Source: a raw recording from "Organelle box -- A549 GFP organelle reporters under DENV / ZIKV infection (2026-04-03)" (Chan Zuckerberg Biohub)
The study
Live A549 human lung adenocarcinoma cells, each well carrying one GFP-tagged organelle marker, were imaged in 3D every 6 h on a spinning-disk confocal under four conditions: two uninfected replicate wells, a dengue-virus-infected well and a Zika-virus-infected well.

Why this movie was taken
It is one field of many in a systematic collection and was not chosen for what it shows. It is an uninfected control, well A4. Left panel: GFP-tagged RPL36, a marker for ribosomes, as a maximum projection that may not span the cells' whole depth, reduced in size, gamma 0.7; the brightest parts can saturate. Right panel: label-free phase of the same field, one plane. Scale 0.352 µm per pixel. Only 4 frames, at 0, 6, 12 and 18 h after the first frame; filming began a few hours after virus was added to the infected wells. Cells can move, divide or detach unseen between frames. Contrast is fixed; bleaching, drift and focus are not corrected. No channel reports infection. Fields of one well may overlap and are not independent replicates.

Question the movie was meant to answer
Without virus, what do the RPL36 signal, its distribution within cells, and the cells' number and shape look like over 18 h, as a baseline for the infected wells?

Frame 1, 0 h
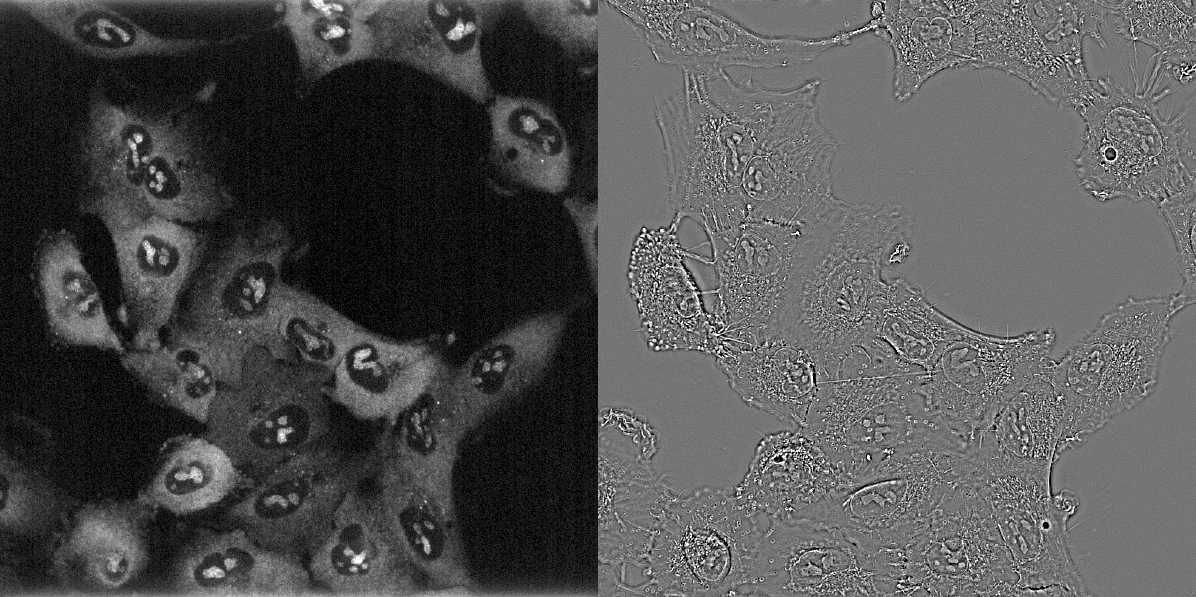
These A549 lung carcinoma cells are building ribosomes, and GFP-RPL36 marks two stages of that process. RPL36 is a large-subunit protein: from other work, it is made in the cytoplasm, imported into the nucleus and assembled with rRNA in the nucleolus, and the pre-60S particles are then exported to join translating ribosomes. The tag fits that route here. Nucleoli are brightest, the cytoplasm carries a diffuse pool, and the nucleoplasm between them stays dark, as expected if RPL36 passes through it quickly or at low concentration. GFP alone cannot separate free protein from assembled subunits.

Most nuclei hold one to several large, irregular, lobed nucleoli, which suggests active rRNA synthesis rather than the compact, rounded nucleoli typical of polymerase I arrest. Cytoplasmic signal differs between neighbours. The compact cell at the island's lower edge outshines the flat cell beside it, probably through greater thickness as well as expression.

Phase shows well-spread cells in contiguous islands around open substrate, with thin fibres at some edges. No clear mitotic figure is visible. Two nuclei lie close together in one upper-left territory, either a binucleate cell or tightly apposed neighbours.

Without virus, the next 18 h should show how far growth, division and crowding alone shift this pattern.

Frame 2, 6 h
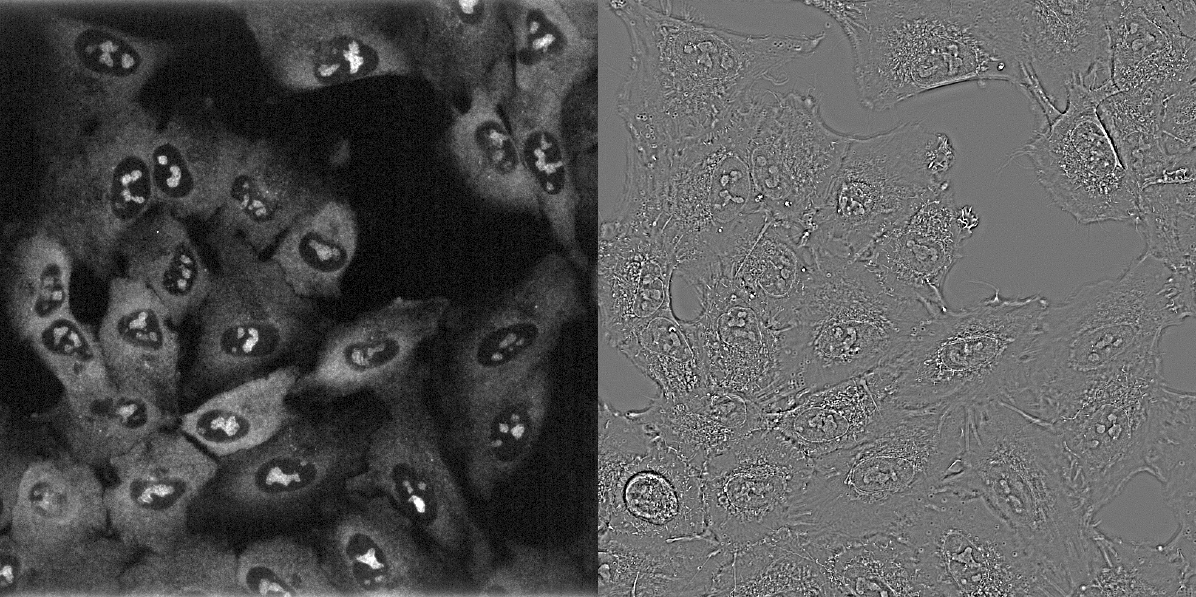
The uninfected cells kept growing and rearranging while ribosome production carried on. About 22 nuclei were in view at 0 h and about 27 are now, and the island has spread into the open substrate, whose share of the field has fallen from about a third to about a tenth. Division probably contributes: two nuclei lie together in the left-edge territory that held one. No clear mitotic figure was caught, though, and migration or drift could also have brought cells in, so individual lineages are uncertain across 6 h.

GFP-RPL36 keeps its pattern of bright, lobed nucleoli, dark nucleoplasm and diffuse cytoplasm, with nucleoli still about twice as bright as the cytoplasm around the nucleus, suggesting that subunit assembly and export continue. Signal still differs between neighbours. A spindle-shaped cell in the lower island stands out. It may be the earlier compact cell, now stretched, but a rounder neighbour fits that position as well, so how far expression rather than thickness sets its brightness stays open.

One lower-left cell has a blurred nucleolar signal, a sharply outlined round centre in phase, and a nucleus almost as bright as its cytoplasm. A cell like this lay about 30 µm away at 0 h. If it is the same one, a thick cell with cytoplasm overlying its nucleus is likeliest; if not, it could be rounding toward mitosis, although its nucleoli have not dispersed.

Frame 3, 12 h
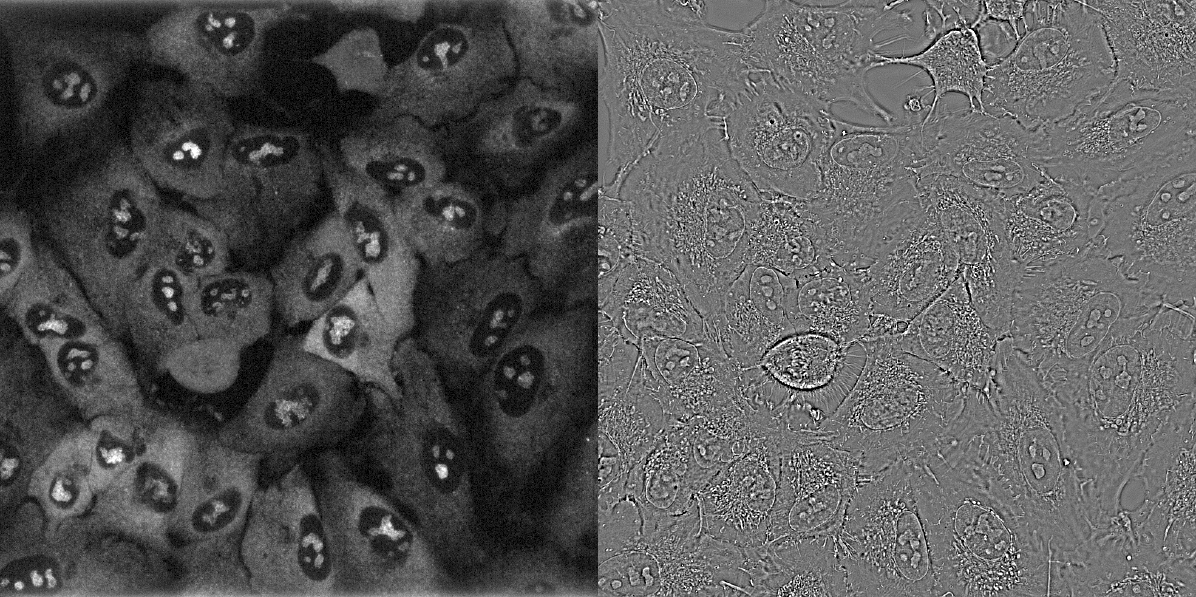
The uninfected cells are still proliferating and have nearly closed their open substrate. About 32 interphase nuclei are in view, against about 27 at 6 h, and spread cells now occupy almost all of the former gap, through growth and migration, with some drift possible.

One central cell is very probably in mitosis: it has rounded up, with a refractile edge and retraction fibres in phase, and its GFP-RPL36 is almost uniform, with neither a dark nucleus nor nucleoli. From other work, CDK1/cyclin B shuts down polymerase I (PMC4449194), nucleoli disassemble and the nuclear envelope breaks down, letting nuclear and cytoplasmic pools mix. Dispersed RPL36 is thus part of the normal baseline.

A contracted, star-shaped cell near the upper gap, held by thin retraction fibres, also has nearly uniform RPL36 and no nucleoli. Star-shaped cells without bright nucleoli occur in other uninfected fields too, so it may be in mitosis before full rounding, although retraction, or a nucleus outside the imaged depth, remains possible.

Neighbouring cells keep lobed nucleoli, so ribosome assembly probably continues despite crowding. Two close cells near the earlier sharply outlined one have small nuclei (about 110 and 145 µm², against a field median near 190) and closely matched cytoplasmic and nucleolar RPL36. They could be its daughters, which strengthens the case for mitosis there.

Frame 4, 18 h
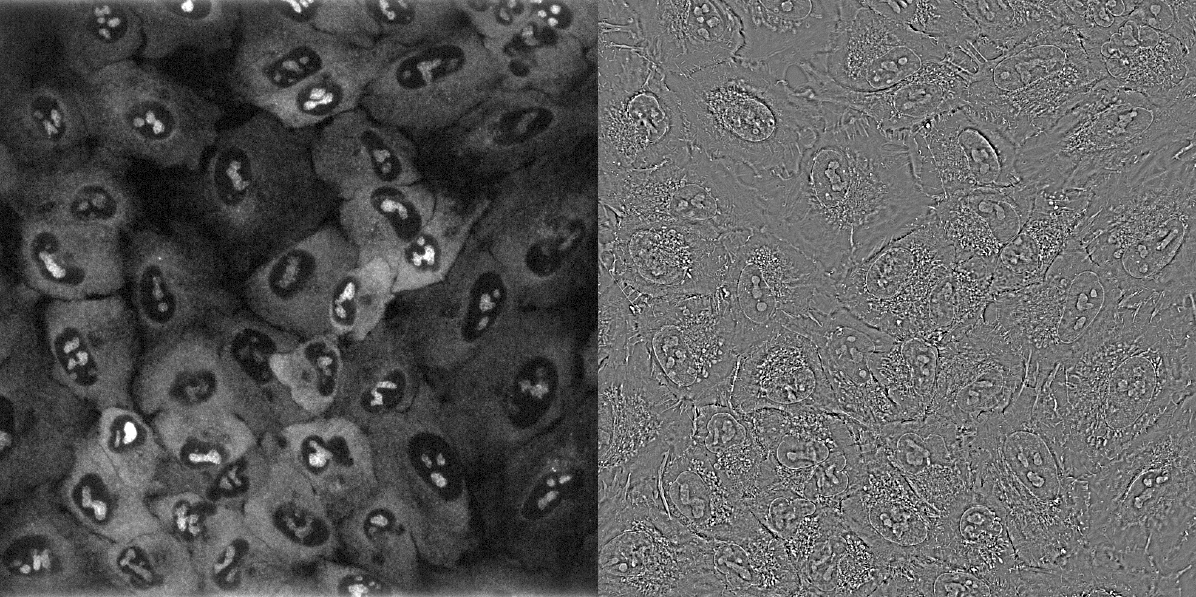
The uninfected cells have gone on dividing into a nearly continuous sheet. About 45 nuclei are in view, against about 32 at 12 h. Several recognisable cells, including the large pair at the right and the central cell with one elongated nucleolus, have moved only about 4 to 12 µm and in different directions, so a shift of the whole field cannot explain the rise. Division probably accounts for much of it, with some migration.

The rounded central cell is gone and interphase cells occupy its area. Two touching cells there have roughly similar cytoplasmic GFP-RPL36, but their nucleoli differ about threefold, so they are weak candidates for its daughters. Two close nuclei near the former star-shaped cell also differ almost threefold in nucleolar signal and visibly in cytoplasmic signal. They do not look like a matched sister pair, so division there is not established.

No cell now shows the dispersed mitotic pattern. Lobed nucleoli and dark nucleoplasm persist throughout, consistent with nucleoli re-forming after division, as known from other work. Where two bright cells adjoined in the centre, about four now lie, which suggests division within a bright lineage. They are narrower and overlap neighbours, from crowding, recent division or both. In this control field, the baseline is proliferation and packing, with RPL36 localisation largely unchanged and persistent brightness differences between cells.

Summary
Uninfected A549 cells built ribosomes while proliferating into a nearly continuous sheet. From other work, RPL36 is made in the cytoplasm, joins large subunits in the nucleolus and returns to the cytoplasm in exported particles. GFP-RPL36 matches that route at every time point: bright, often lobed nucleoli, dark nucleoplasm and diffuse cytoplasm. This steady distribution suggests, but does not measure, continuing assembly and export.

At 0 h, about 22 nuclei lay in well-spread cells around open substrate. By 6 h there were about 27, and cells had entered the gap. By 12 h about 32 nuclei were present and the gap had nearly closed. One rounded cell with retraction fibres and almost uniform RPL36 was very probably in mitosis, when nucleoli and the nuclear envelope break down; a star-shaped cell without nucleoli may have been too. By 18 h about 45 nuclei were packed together, and interphase cells occupied the rounded cell's area. Division probably drove much of the increase, with migration contributing.

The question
The movie answers this partly. All four frames show RPL36 in nucleoli and cytoplasm, with dark nucleoplasm in interphase cells. Mean GFP signal over cell-covered area stays within about 13% across 18 h, and typical nucleoli stay about twice as bright as the surrounding cytoplasm, so no field-wide loss or redistribution is evident. Whole-field signal rises by about half as cells fill the substrate. Neighbours differ in brightness throughout. The 12 h frame adds a mitotic exception that should not be mistaken for an infection effect; cells without bright nucleoli occur in other uninfected fields as well. Nuclei roughly double from 0 to 18 h, while cells change from spread islands to a packed sheet, some becoming narrower or overlapping. Six-hour gaps hide divisions, deaths and arrivals, so the count is not a proliferation rate. Three other uninfected fields, from both wells, also fill in, but from different starting densities, so infected wells should be compared at matched density.

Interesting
1. Bright cells sit beside dim ones throughout; two bright cells adjoin in the centre at 12 h and about four at 18 h. Related cells may inherit a tag-expression level; thickness and overlap may also contribute. Clonal inheritance is plausible but unproven. Imaging every 10 to 15 minutes with a volume marker would allow lineage-matched concentrations to be compared.

2. The central cell with one elongated nucleolus has a nucleolus only about 1.2 times as bright as its cytoplasm at both 12 and 18 h, against a typical ratio near 2. Its cytoplasm is not unusually dim, so low tag expression alone does not explain this. It may hold less RPL36 in assembly, or its nucleolus may be partly outside the imaged depth. Persistence is moderately certain, its cause unknown. Nascent rRNA labelling, with a second nucleolar marker in full-depth stacks, would separate these.

3. Nuclei increased about 40% from 12 to 18 h, against about 20% in each earlier interval, and counting only nuclei wholly inside the field gives the same pattern. Partly synchronous division could explain this, but so could arrivals or small numbers; recognisable cells moved in different directions, so field shift alone is unlikely. Confidence is low. Frequent imaging with a cell-cycle reporter over a larger registered area would test it.

